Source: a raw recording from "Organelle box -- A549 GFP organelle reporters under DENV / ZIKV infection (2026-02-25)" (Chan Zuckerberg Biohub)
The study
Live A549 human lung adenocarcinoma cells, each well with one GFP-tagged organelle marker, were imaged in 3D every 6 h on a spinning-disk confocal in two uninfected wells, a dengue-infected well and a Zika-infected well.

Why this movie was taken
It is one of nine fields of dengue well C5 with the GOLGA2 marker, from a survey across markers and conditions; it was not chosen for what it shows. Left: GFP-GOLGA2 (Golgi apparatus marker), a maximum projection that may not span the cells' whole depth, reduced in size, gamma 0.7, fixed contrast; the brightest parts can saturate. Right: label-free phase, one plane, reconstructed from brightfield. Only a minority of cells on this plate appear to carry the tag. Nothing reports which cells are infected. Four frames, at 0, 6, 12 and 18 h after the first; filming began a few hours after virus was added, dose not given. Scale 0.352 µm per pixel. Cells can move, divide or detach unseen between frames. No bleaching, drift or focus correction was added. Fields of one well may overlap and are not independent replicates.

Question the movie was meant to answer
In a dengue-exposed well, do the GOLGA2 signal and the cells' appearance in phase change over 18 h, and if so how?

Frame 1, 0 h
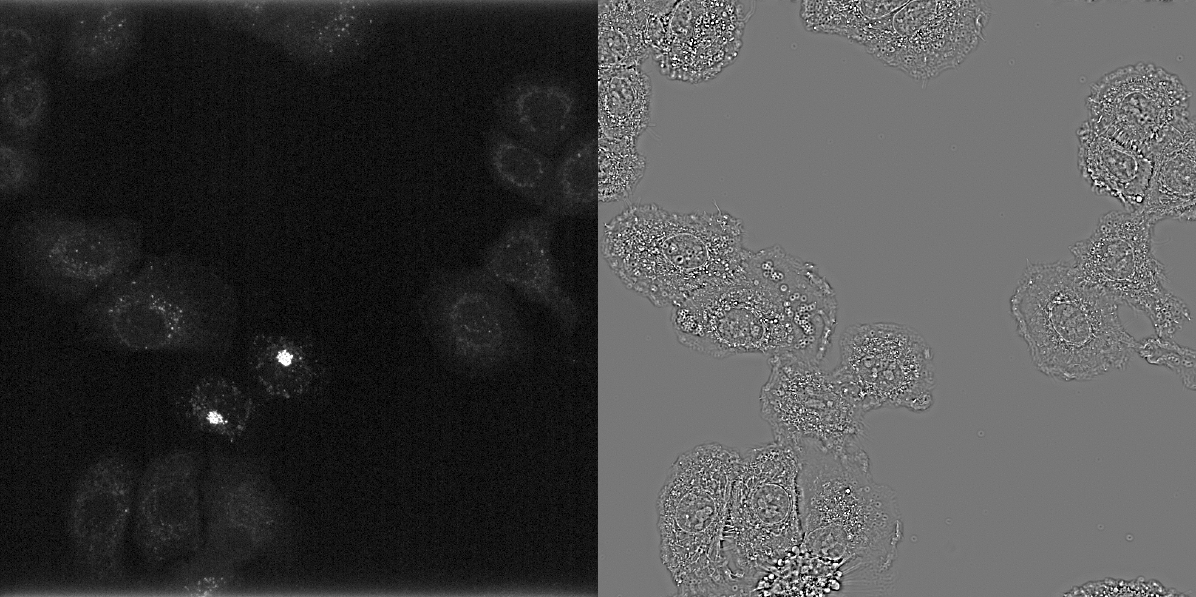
These A549 lung epithelial cells route newly made proteins from the ER through the Golgi, and GOLGA2 (GM130) is a matrix protein on the Golgi's entry, cis face, where it helps tether incoming vesicles and link stacks into a ribbon beside the nucleus. From other work, dengue copies its RNA on remodelled ER membranes, and its new particles pass through the Golgi, where furin cleaves prM during maturation. The experiment asks whether exposure to the virus disturbs this organelle or the cells carrying it.

Only two cells clearly carry the tag. Each holds GOLGA2 in one dense cluster about 5 µm across, with fainter puncta scattered around it, so their Golgi is compact rather than dispersed; saturation hides its inner structure. These cells are adjacent, small and similarly bright, so they may be sisters from a recent division. Their neighbours show only weak perinuclear haze and specks, probably autofluorescence or very low expression.

In phase, most cells are spread in small islands with intact edges and visible nuclei. One cell is rich in round vesicles of about 2 to 3 µm, perhaps lipid droplets or endolysosomal vacuoles; uninfected cells on this plate hold similar clusters, so they are no mark of infection. A coarse, blebbed granular mass on the lower trio is probably a dying or dead cell. With virus already present for hours, this is no pre-infection baseline.

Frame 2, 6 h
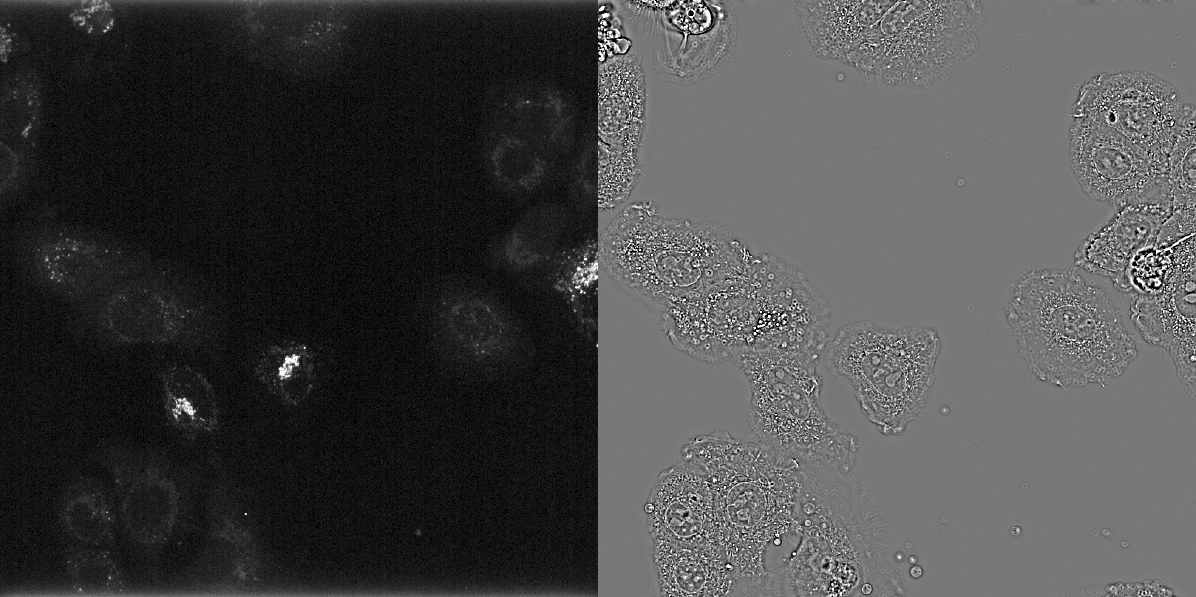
The two tagged cells have opened up their Golgi. GOLGA2 has gone from one round cluster to an irregular, lobed patch roughly 8 to 10 µm long, still beside the nucleus, while the cells have moved apart and one has spread into a triangle. This fits sister cells rebuilding a Golgi ribbon as they flatten after division, though neither the division nor infection status was seen. Lobed, juxtanuclear patches like these also occur in uninfected cells on this plate, so the shape needs no viral cause, and the Golgi has not dispersed through the cytoplasm.

A third tagged cell has entered at the right edge, probably by migrating. Its GOLGA2 is spread over many clumps and puncta, but the edge cuts it off and it has no earlier frame, so this is not evidence of fragmentation over time.

In phase, rounded granular bodies have appeared at the upper left and beside the new cell. At the upper left, a rounded body with bright specks in the GFP channel now sits over a thin, drawn-out skirt where a cell had been spread, which suggests that cell has contracted and is dying. The blebbed mass on the lower trio has moved or detached; a smaller granular patch now lies on or in the lower-right cell and may be a remnant. The vesicle-rich cell keeps many of its round vesicles and has gathered a dark granular cluster beside its nucleus. Most islands remain spread.

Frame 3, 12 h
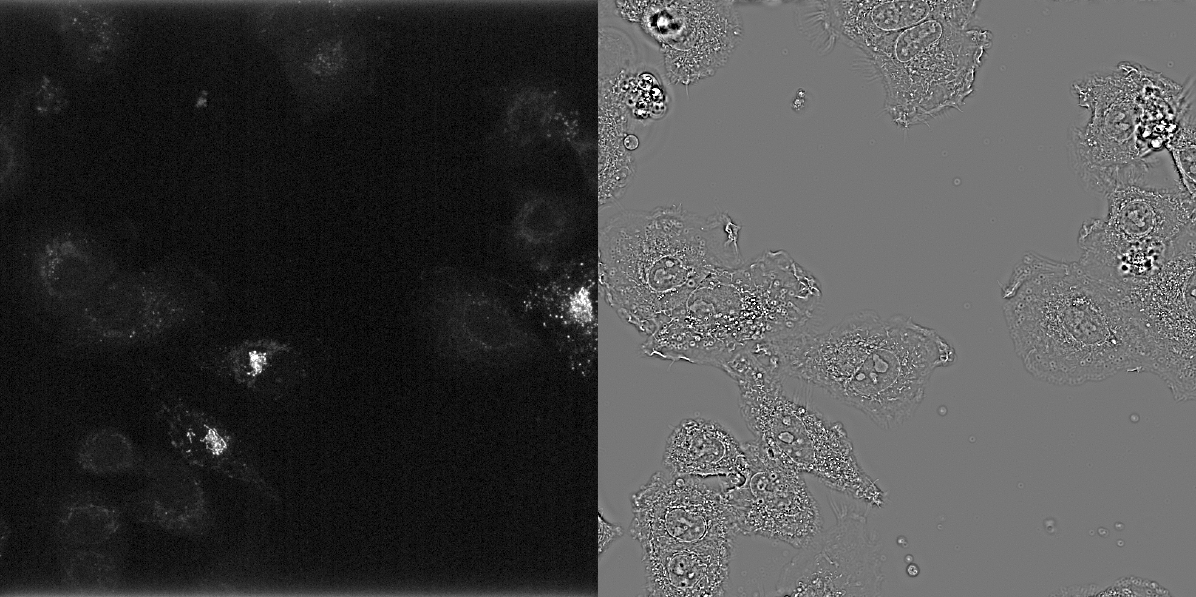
The two tagged cells are migrating and reshaping while keeping a central Golgi, and their Golgi now differ. The cell that has spread out broadly has drawn GOLGA2 into a somewhat tighter mass, about 8 µm long instead of 10. Its partner, now a long spindle, has loosened its Golgi: the core is about 10 µm long instead of 8, separate strands lie beside it, and roughly 18% of the signal lies more than 5 µm from its centre, up from about 10%. Stretching of the ribbon in an elongating cell probably explains this, since uninfected cells show equally extended Golgi, though infection remains unknown.

The third tagged cell now shows a dense GOLGA2 core with puncta scattered well beyond it. Its Golgi may have gathered, or the cell may have moved or turned to expose more of it; either way, its earlier scattered look was not a one-way breakup.

One untagged cell has probably divided. Where the lower island had one large central cell with a nucleus about 15 µm across, two smaller cells now lie, with nuclei of about 12 to 14 µm. Mitosis itself fell between frames, and a neighbour could have moved in instead.

Death probably continues alongside. A coarse granular mass with GFP-channel specks now overlies the upper-right island, which appears to have one fewer spread cell, while similar bodies persist at the upper left and near the third cell. They may be on or inside neighbours. Several living cells have ruffled margins, and the upper pair bears fine retraction fibres.

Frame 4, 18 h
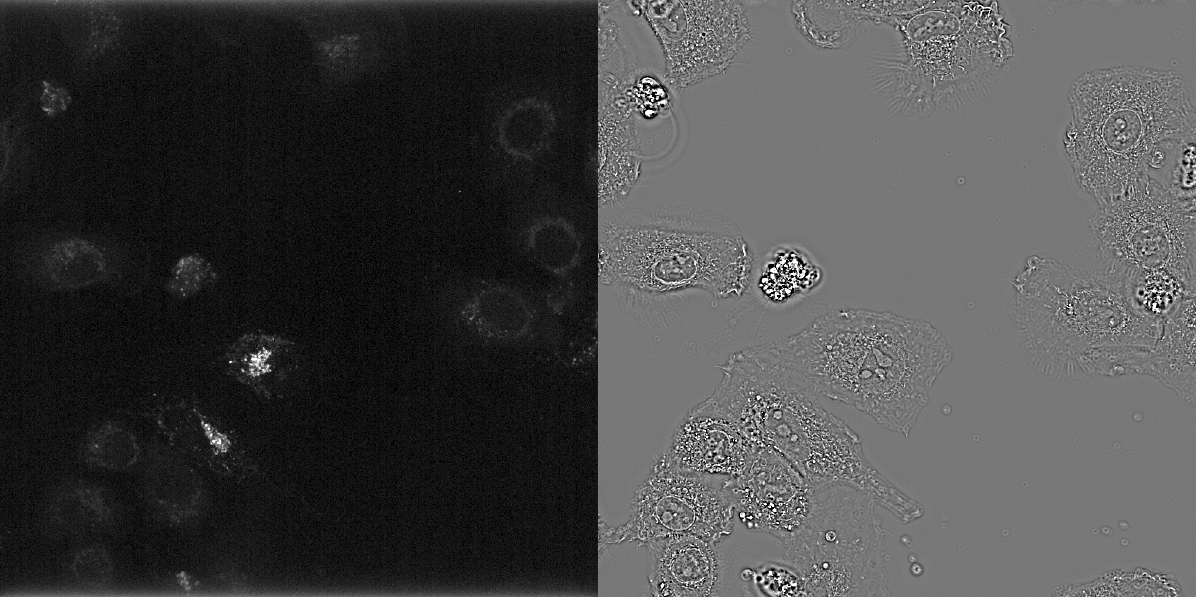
One untagged cell has probably died. Of the two cells that adjoined at mid-left, only one is still spread, and beside its edge sits a rounded, densely granular body about 19 µm across, with weak speckled signal and fine fibres reaching outward. This suggests that its partner, the vesicle-rich cell, contracted and blebbed, as in apoptosis, although the partner could have migrated and a floating dead cell settled there. Another granular body has appeared among the cells at the bottom. The upper-right cell no longer carries its granular mass, but a similar body lies beside it at the field edge, so the mass may only have moved.

The two tagged cells stay attached and keep GOLGA2 beside the nucleus. The broad cell's Golgi is looser, with about 16% of its signal more than 5 µm from the centre, up from 10%. The other cell has widened at one end and trails a long tail, and its Golgi is an elongated patch with strands around it. Neither cell's total signal shows a consistent fall over the movie, so the dimmer cores mainly reflect marker spread over a larger area. The third cell has largely left the field, so its signal loss is not Golgi loss.

Over 18 h, the Golgi loosened moderately without dispersing. Cells covered about 38% of the field at the start and 39% now, whereas three uninfected fields on this plate gained about half again in cover and showed no such granular bodies. Cell loss in this well therefore exceeds the turnover in those fields; dengue is the likely cause, but nothing here shows that the dying cells were infected.

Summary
In A549 cells, GOLGA2 marks the cis-Golgi, where cargo from the ER enters the ribbon; from other work, dengue particles pass through the Golgi during maturation. At 0 h, two small adjacent tagged cells, possibly sisters, each held one compact Golgi cluster about 5 µm across. By 6 h they had separated and spread, and each Golgi had opened into a lobed patch 8 to 10 µm long beside the nucleus. At 12 h the broad cell's Golgi was tighter again, while the spindle cell's was longer and looser with separate strands. At 18 h the broad cell's had loosened too, yet neither had dispersed. A third tagged cell showed scattered GOLGA2 at 6 h and a dense core at 12 h, then largely left the field.

Among untagged cells, one in the lower island probably divided between 6 and 12 h. Several probably died: one rounded at the upper left by 6 h, one may have been lost from the upper-right island by 12 h, and a vesicle-rich mid-left cell had probably become a granular body by 18 h. Most others stayed attached.

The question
Yes, with limits on cause. The GOLGA2 pattern changed from compact clusters (0 h) to lobed patches (6 h) and then to looser, strand-bearing masses, most clearly in the spindle cell from 12 h. Total signal did not fall consistently, so the dimmer cores mainly reflect redistribution. Uninfected fields on this plate contain Golgi just as lobed and extended, so no dengue effect on the Golgi is shown. In other cell types, dengue dispersed GM130 by 48 h after infection (PMC8648732), later than this movie probably reaches.

Phase changed more distinctively. Granular bodies accumulated here and in two other fields of this well, but not in three uninfected fields from two wells. Cell cover here stayed near 38 to 39%, while it rose about 1.5-fold in the uninfected fields; the other two dengue fields gained about 1.1- to 1.3-fold. This fits dengue-associated death and reduced net growth, but it is one dengue well, its fields are not independent, and no signal reports which cells are infected.

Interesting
1. Cell death appears to be this well's clearest difference from uninfected wells. Dengue can kill A549 cells, with 4 to 16% sub-G1 at 48 h depending on dose (PMC3817122). The vesicles in the mid-left cell that probably died are a poor warning sign, because uninfected cells carry similar ones and it kept many at 6 h. Imaging every 10 min with a caspase reporter, then staining for dengue NS3 or E protein, would show whether dying cells are infected or are bystanders.

2. Granular bodies remain on or beside spread cells, near the third tagged cell's position from 6 to 18 h and at the upper left at 12 and 18 h. Neighbours may be holding or engulfing dead cells, as epithelial cells can, but simple adhesion is equally plausible. Membrane labelling, a pH-sensitive corpse dye and 3D imaging would distinguish these.

3. The two tagged cells opened their Golgi together by 6 h, then diverged with their shapes, the spindle cell loosening first. Post-division ribbon assembly followed by shape-dependent remodelling is plausible, with moderate-to-low confidence. Filming uninfected cells through mitosis, then on micropatterns that fix their shape, would test it.

